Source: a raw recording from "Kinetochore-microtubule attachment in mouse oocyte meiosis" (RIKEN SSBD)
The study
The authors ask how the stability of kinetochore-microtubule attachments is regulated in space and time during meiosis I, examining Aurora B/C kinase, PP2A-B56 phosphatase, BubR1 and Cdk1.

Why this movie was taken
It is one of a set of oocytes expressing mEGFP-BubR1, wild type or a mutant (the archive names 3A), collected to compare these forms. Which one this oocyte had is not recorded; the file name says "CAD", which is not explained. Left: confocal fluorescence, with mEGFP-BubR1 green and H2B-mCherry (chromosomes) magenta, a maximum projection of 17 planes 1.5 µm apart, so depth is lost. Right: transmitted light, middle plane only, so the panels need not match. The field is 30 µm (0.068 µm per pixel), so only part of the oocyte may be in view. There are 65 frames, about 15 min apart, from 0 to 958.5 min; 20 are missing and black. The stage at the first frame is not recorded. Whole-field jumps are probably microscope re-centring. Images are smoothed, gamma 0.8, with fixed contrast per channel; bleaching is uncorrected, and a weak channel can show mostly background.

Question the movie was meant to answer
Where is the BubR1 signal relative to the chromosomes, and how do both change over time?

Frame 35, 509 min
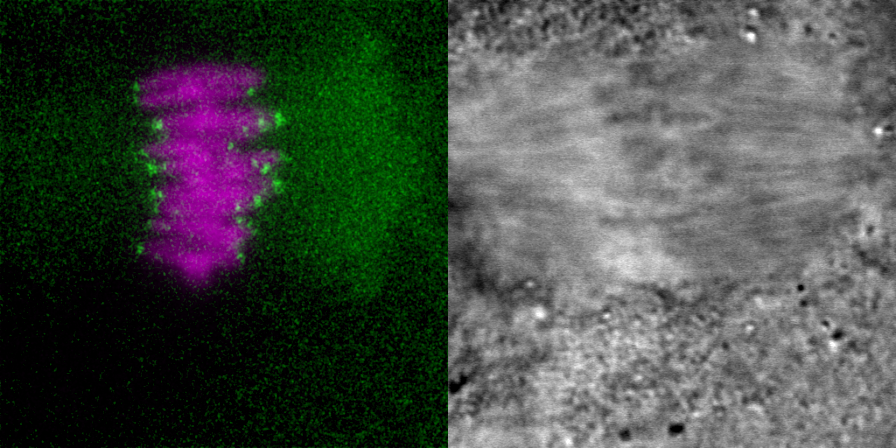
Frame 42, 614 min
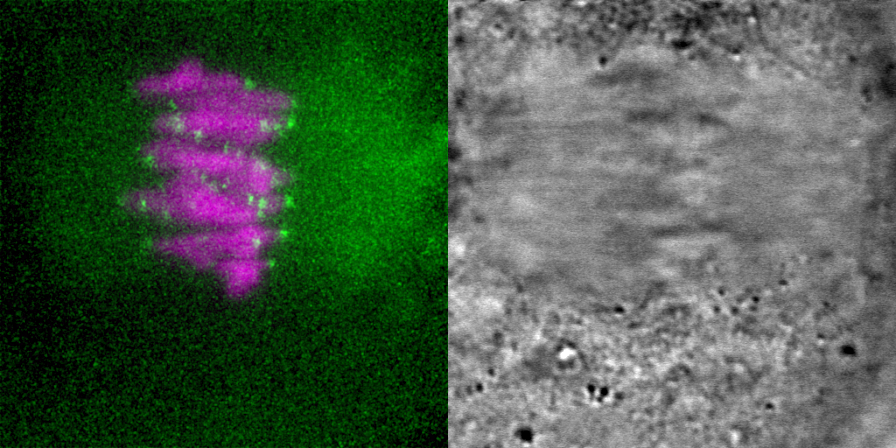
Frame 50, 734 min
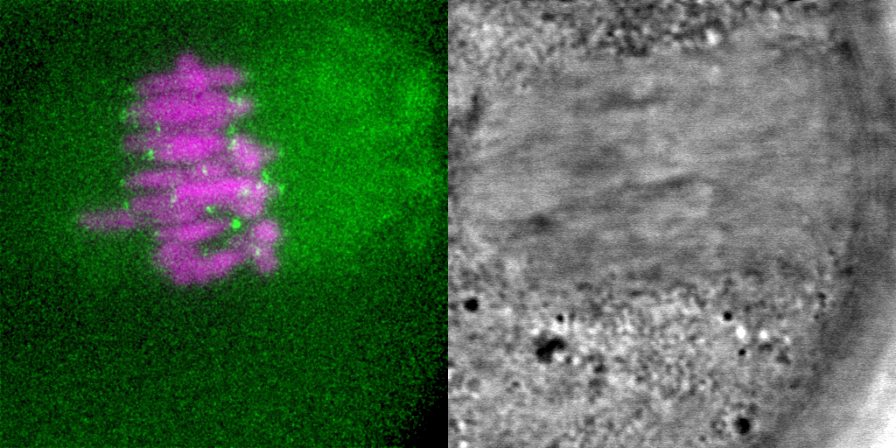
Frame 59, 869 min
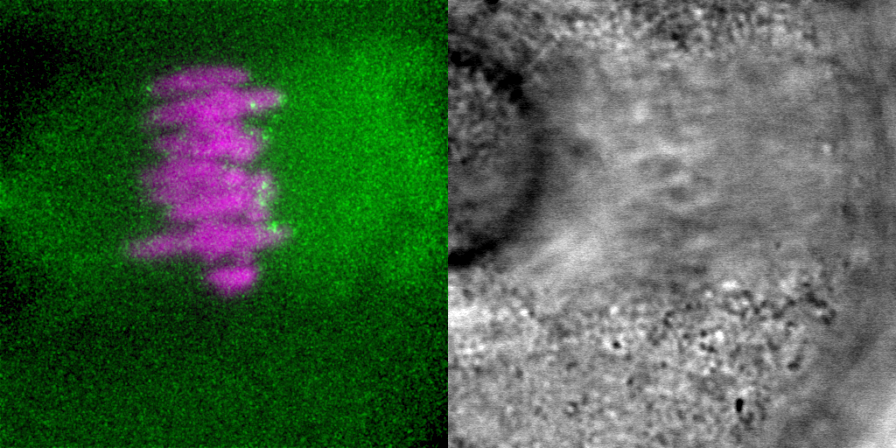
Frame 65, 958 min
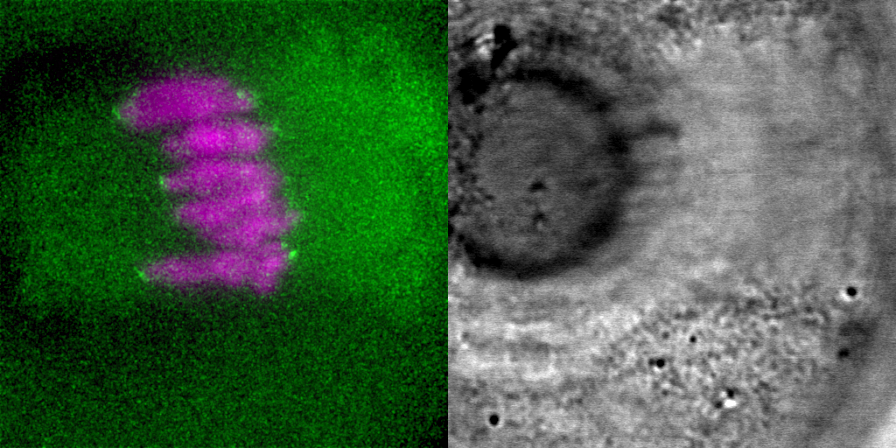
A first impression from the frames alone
One bivalent may stay off-centre toward the inner pole for about six hours. The notes treat the thin inner-side projections as repeated, separate excursions. Across the sheets (599, 629, 644, 704, 734, 764, 809, 839, 869, 899, 929, 958 min) a thin chromosome reaches toward the inner pole from almost the same place, roughly two thirds to nine tenths of the way along the plate, drifting slowly toward its lateral end. Its tip carries a BubR1 focus in some frames (629, 839 and 958 min). Inference: this may be one bivalent with chronically unbalanced attachment, for example a partly merotelic one, rather than random loss of alignment. From other mouse-oocyte work, one poorly attached bivalent can be enough to hold the checkpoint, so it is a candidate cause of the arrest. The notes saw no projection at 719 min, so it would have to retract at times, and identity across gaps is not proven.

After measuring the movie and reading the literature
One chromosome pair probably sits off-centre for hours
In one mouse egg cell that had not divided by the end of a 16-hour recording, a chromosome stuck out towards the inner end of the spindle at one slowly drifting place in all 14 frames imaged over the last 3.7 hours, most probably one chromosome pair, but the flattened images cannot prove that or show why.

What is missing comes first. Whether this is one bivalent, whether the plate turns, how the bivalent is attached and whether it blocks division need z-stacks, a microtubule label and ablation. None can be tested in a maximum projection.

Seen, in one oocyte: a plate forms by about 480 min and does not divide by 958 min. In 14 of 14 imaged frames from 734 to 958 min, the largest inner-face excursion (1.5-4.1 µm) lies at one place, drifting from about 0.72 to 0.89 of plate length. A smooth path this strong is not expected if positions were random (p=0.001). I infer one displaced bivalent near the rim, at about 75%.

Several measurements go the other way. In frames 40-49 the path does not pass 5% (p=0.052); the position alternates, three frames are black, and the projection is gone at 719 min. So the claimed six hours is not shown. Without tilt correction the row is the maximum in 12 of 14 frames and the drift is only borderline. The outer face has its own stable projection in frames 56-62, and outer bumps drift the opposite way, which allows slow turning about the spindle axis or a generally loose plate rim.

Could projection create it? The protruding chromatin itself is real in the pixels and survives different thresholds. But flattening can merge two bivalents into one long row, hide an exchange between bivalents, and turn rotation into drift. The late row is about 8-11 µm long, while isolated early bivalents are 5-6 µm, so overlap or stretching must be involved. Missing frames and 15-min sampling add gaps.

BubR1 at the tip is the brightest on the inner face in 6 of 6 imaged frames from 60 to 65, though narrowly in frame 65, and generally not before. Outer-face foci are brighter in raw value. A large round body near the inner pole at that time may shade neighbouring kinetochores.

Cause is untested. Merotely cannot be judged. A role as sole cause of the arrest is unlikely: outer kinetochores also keep BubR1, and L10 fails to divide without a fixed projection. None of three other movies repeats it; L23 shows only a brief displacement before anaphase.

The nearest paper opened, on Kif11-haploinsufficient oocytes, already links the plate's outer region to merotely with delayed or blocked anaphase; others describe a few misaligned bivalents as having little effect. What is left is one example of a long-lasting projection, of unknown condition. The source's full text was not available.

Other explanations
1. Over-stretched or long, roughly aligned bivalent (about 30%; it can still be a single bivalent). For: row of about 8-11 µm with foci at both ends. Against: intensity dip or step 4-5 µm from the tip in frames 43, 48, 50 and 63, as if a thin chromosome overlaps another.
2. Different bivalents in turn (about 25% for frames 50-65, about 60% for all of 40-65). For: alternation in frames 40-44, absence in frame 49. Against: smooth path in frames 50-65.
3. Slow turning of the plate about the spindle axis. For: opposite drift of outer bumps. Against: little shift of the overall pattern, but front and back layers can cancel. Not excluded.
4. General loosening of a long-arrested plate, with several rim bivalents projecting on either face. For: the outer-face projections in frames 40-44 and 56-62. Against: the inner one lasts longest and reaches furthest in frames 50-65.
5. Mechanical or optical effect of the large round body by the inner pole, obvious in frames 59-65. It cannot explain frames 40-56, but could dim inner-face BubR1 and make the tip stand out.
6. Unequal centromere strength within the bivalent. Untested; strain not recorded.
7. Noise, re-centring or threshold artefact: rejected.

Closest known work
Nearest opened: PMC12457643 (passages). In Kif11-haploinsufficient mouse oocytes, outer-region bivalents fail to stretch, merotely is more likely there, and anaphase is delayed or blocked. Same: rim position with arrest. Differs: genotype, and the bivalent here projects along the spindle. Left as new: only that one rim projection can persist for 3.7 h in one oocyte.
PMC3220673 (passages): one bivalent in a half-oocyte keeps the checkpoint active for hours. Differs: cut oocytes, no off-centre bivalent in a full plate.
PMC3898714 (passages): says rare misaligned bivalents do not affect the first division and the response to a few is weak. Counts against a causal role here.
PMC5665484 (passages): cites earlier work that several misaligned bivalents have no impact on meiosis I timing; its own arrest is DNA damage.
PMC6063951 (passages): orientation of bivalents with unequal centromeres in hybrid oocytes. Differs: no persistent displacement in the passages read.
PMC6680117 (search abstract only): merotelic or lateral attachments common in metaphase II.

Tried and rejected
Re-centring or whole-plate shift as cause: rejected. Threshold dependence: none between 40 and 75. Continuous six-hour track: not supported. Fixed projections as an inner-face peculiarity: rejected, the outer face has one in frames 56-62. Tip BubR1 special throughout: rejected, only frames 60-65. Same measurement on L10 and L23: turning, loose plates make it unreliable. Linking the projection to the isolated lower-left bivalent of frames 21-26: not possible, the spindle swings by about 90 degrees around frames 32-35. A check lengths are larger than a check because its fit leaves projections out, so lengths are from a check.

